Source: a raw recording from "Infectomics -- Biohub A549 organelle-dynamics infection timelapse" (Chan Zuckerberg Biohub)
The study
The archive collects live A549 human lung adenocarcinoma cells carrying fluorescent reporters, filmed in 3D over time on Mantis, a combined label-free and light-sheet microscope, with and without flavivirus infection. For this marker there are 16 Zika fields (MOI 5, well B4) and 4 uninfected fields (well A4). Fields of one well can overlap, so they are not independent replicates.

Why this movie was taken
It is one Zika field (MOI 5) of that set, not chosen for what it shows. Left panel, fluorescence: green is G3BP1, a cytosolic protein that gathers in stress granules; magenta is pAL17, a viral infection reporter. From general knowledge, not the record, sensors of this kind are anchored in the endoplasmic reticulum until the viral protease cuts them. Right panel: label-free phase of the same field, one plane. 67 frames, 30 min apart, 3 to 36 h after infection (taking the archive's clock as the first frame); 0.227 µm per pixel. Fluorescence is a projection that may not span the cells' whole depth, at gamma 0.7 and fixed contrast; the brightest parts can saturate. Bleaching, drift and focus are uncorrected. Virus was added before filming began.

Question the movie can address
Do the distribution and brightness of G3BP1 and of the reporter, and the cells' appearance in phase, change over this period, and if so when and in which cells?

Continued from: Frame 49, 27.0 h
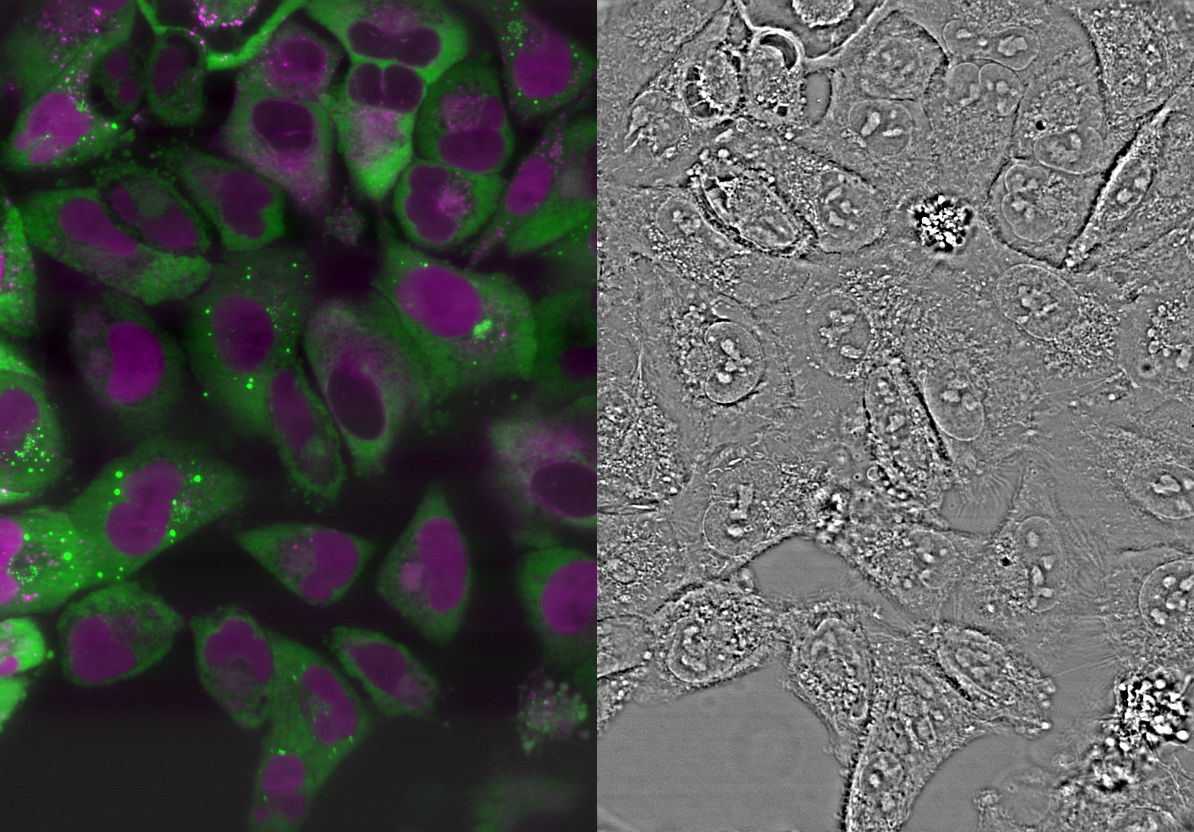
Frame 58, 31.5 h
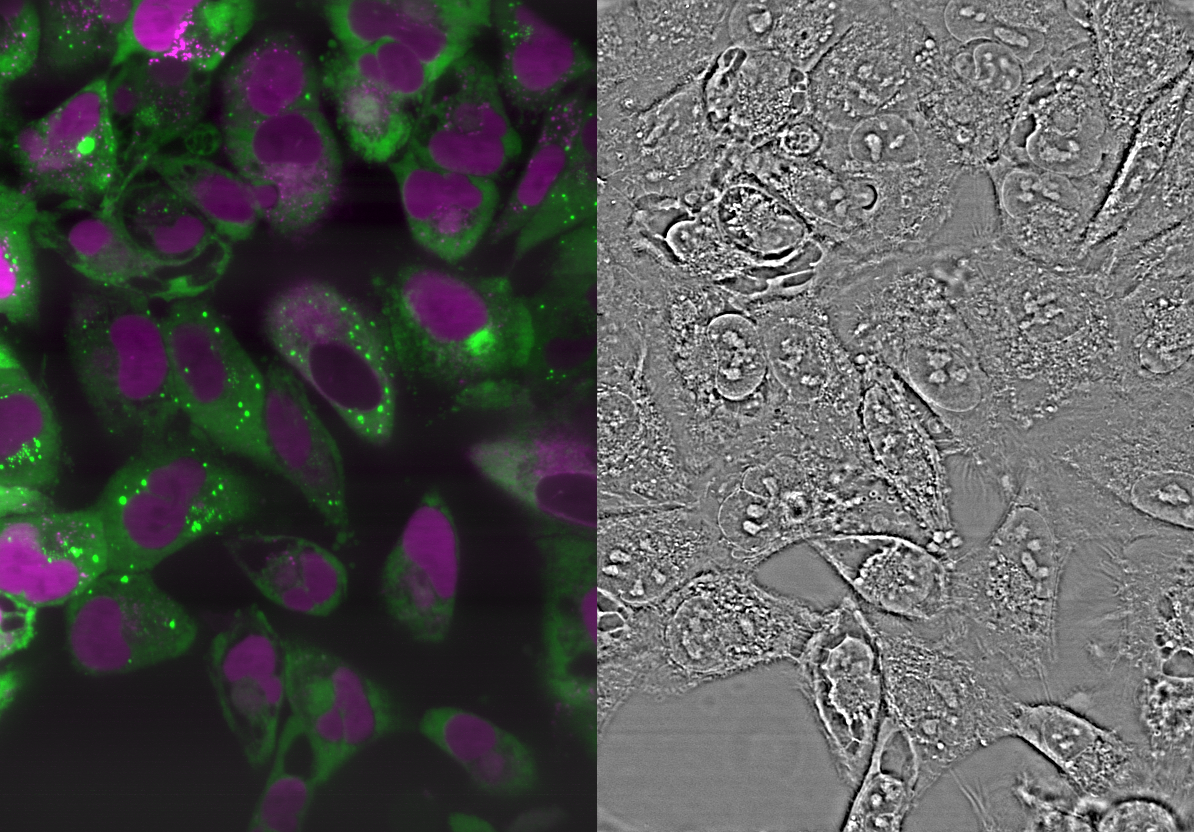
Stress-granule assembly and cytoplasmic vacuolation are now spreading through the infected culture. The central cell with a dark nucleus and mesh-like cytoplasmic pAL17 keeps diffuse G3BP1 through 31 h, while the reporter gathers at one side of the nucleus. Half an hour later foci fill its cytoplasm. Such a sudden onset fits switch-like condensation once enough initiation stalls. Its nuclear pAL17 stays below the cytoplasmic level, so in this cell, unlike most, foci appear without visible cleavage.

In the upper-left cell with nuclear pAL17, one juxtanuclear focus about 2 µm across at 28 h grows to nearly 4 µm by 31.5 h, probably by fusion or recruitment. The left-edge granules persist.

The two vacuolated daughters of the top triangular cell seem to become one rounded body holding two nuclei by 28.5 to 29.5 h, as when cytokinesis regresses, though overlap could mimic this. In the group just below, G3BP1 is progressively confined to strands around dark compartments, with rounded outlines in phase and a crescent nucleus. Two lower cells thin similarly by 31.5 h. ER-derived vacuoles swell in Zika-infected cells in other work; engulfment of one cell by another or retraction could also contribute.

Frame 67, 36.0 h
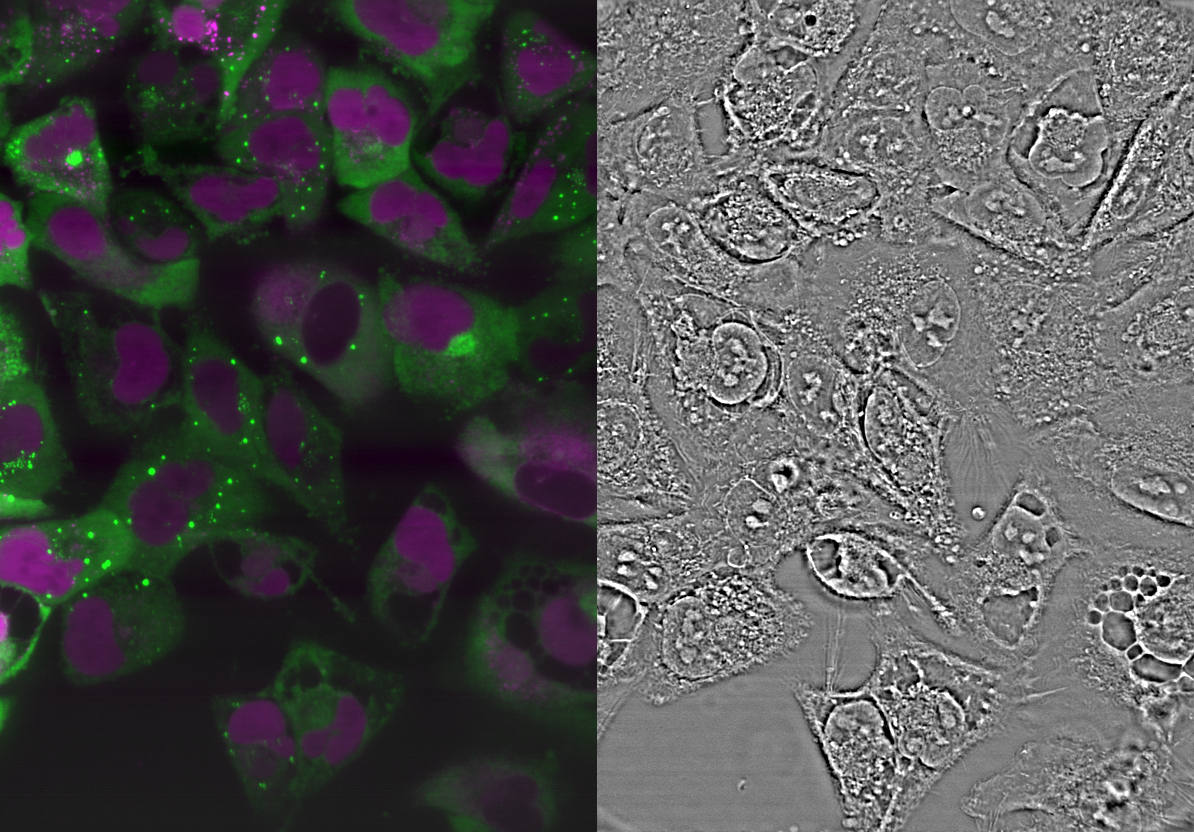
Two late states now dominate the culture: stress granules that persist, and cytoplasm hollowed by vacuoles. In the central cell, the many foci become fewer between 31.5 and 36 h, but the survivors are no larger than the biggest were at onset, which fits partial dissolution better than steady fusion. Its nucleus stays dark, so there is still no sign of reporter release. The large body in the upper-left cell persists, shrinking slightly to just over 3 µm, as does the juxtanuclear body in the G3BP1-rich cell.

In the lower-right edge cell, sharply bounded vacuoles are distinct by 32.5 h and then fill much of the cytoplasm, excluding G3BP1 and pushing against the nucleus. The spindle-shaped cell nearby opens two, and the pair below forms a cluster. These fit the ER-derived swelling described for Zika, though neither marker identifies their membranes. In the upper-left group, the largest dark compartment instead shrinks and closes by 36 h, so such spaces can be reversible.

The brightest pAL17 cell at the top appears only as puncta by 35 h, but a nucleus-shaped signal is back in the same place at 36 h, so death is not established. Two uninfected fields at this time show diffuse G3BP1, dark nuclei and no such vacuoles, which supports infection as the cause.

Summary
G3BP1 reports whether translation-initiation stress condenses cytosolic RNA and protein into granules; nuclear pAL17 probably reports reporter freed by viral protease. From 3 to about 11 h the A549 cells crawled, contracted and divided, with diffuse G3BP1 excluded from interphase nuclei and pAL17 mainly outside nuclei. Nuclear pAL17 stood out in a few cells by 11.5 to 13.5 h and outweighed the cytoplasmic signal in most measurable cells from 16.5 h. The left-edge cell formed many G3BP1 foci at 15.5 h, largely lost them by 17.5 h, then formed a lasting second set from 18 h. Foci appeared in several more cells between 17 and 22.5 h, usually once nuclear pAL17 had reached or passed the cytoplasmic level, and in a central cell suddenly at 31.5 h. Some cells died from about 20 h, at least three after showing foci, while others still divided, two of them slowly. Vacuoles hollowed several cells from about 27 h, most clearly after 32 h. A plausible sequence is viral protein production, stalled translation, then ER damage, but the cells did not all follow it.

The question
All three readouts change, at different times in different cells. G3BP1 moves from smooth cytoplasm (3 to 15 h) to foci in one cell (15.5 h), then in many by 36 h; the count of focus-like spots rises about fourfold between 15 and 36 h. The median nuclear-to-cytoplasmic pAL17 ratio stays near 0.7 until 13.5 h, passes 1 by 16.5 h and reaches about 1.7 by 27 h. Phase shows fragmentation from 20 h and large vacuoles by 36 h. Two uninfected fields show none of this: the ratio stays near 0.5 to 0.7 for most of the film, spots do not increase, no comparable vacuoles are evident, and cells spread over more of the field while the infected layer recedes. Diffuse brightness is less telling. G3BP1 falls by about half here but by about 30% in the uninfected fields, so bleaching may explain much of it, with thinning, loss into granules or lower expression possible for the rest. The contrast makes infection the likely cause, but it compares one infected field with two fields of a single uninfected well.

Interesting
1. Reporter release and granules usually go together, but the link is loose. In dim cells the foci arrived as nuclear pAL17 overtook the cytoplasm, yet the central cell has granules with a dark nucleus from 31.5 h, while a spindle-shaped cell with high nuclear pAL17 stayed granule-free for many hours. Innate sensing may precede visible cleavage, or stress may come from neighbours. The two exceptions are fairly certain, their cause is not. Test by staining dsRNA, NS3 and phospho-eIF2α, with PKR knockout.

2. One cell makes a transient, then a sustained granule response, and other cells hold a single juxtanuclear G3BP1 body, one growing from about 2 to 4 µm in three and a half hours. The body may be a matured granule, a replication-associated compartment, or condensed viral RNA, since Zika RNA is prone to G3BP1-dependent condensation in other work (PMC10830107). I am confident of the timing, unsure of identity. Test with viral RNA FISH, eIF3 or TIA1 staining, cycloheximide and photobleaching.

3. The most vacuolated cells at 36 h show few or no granules, suggesting alternative late fates or granules lost as the ER swells. This is tentative, from few cells. Test with the archive's SEC61B marker and lineage tracking across all infected and uninfected fields.

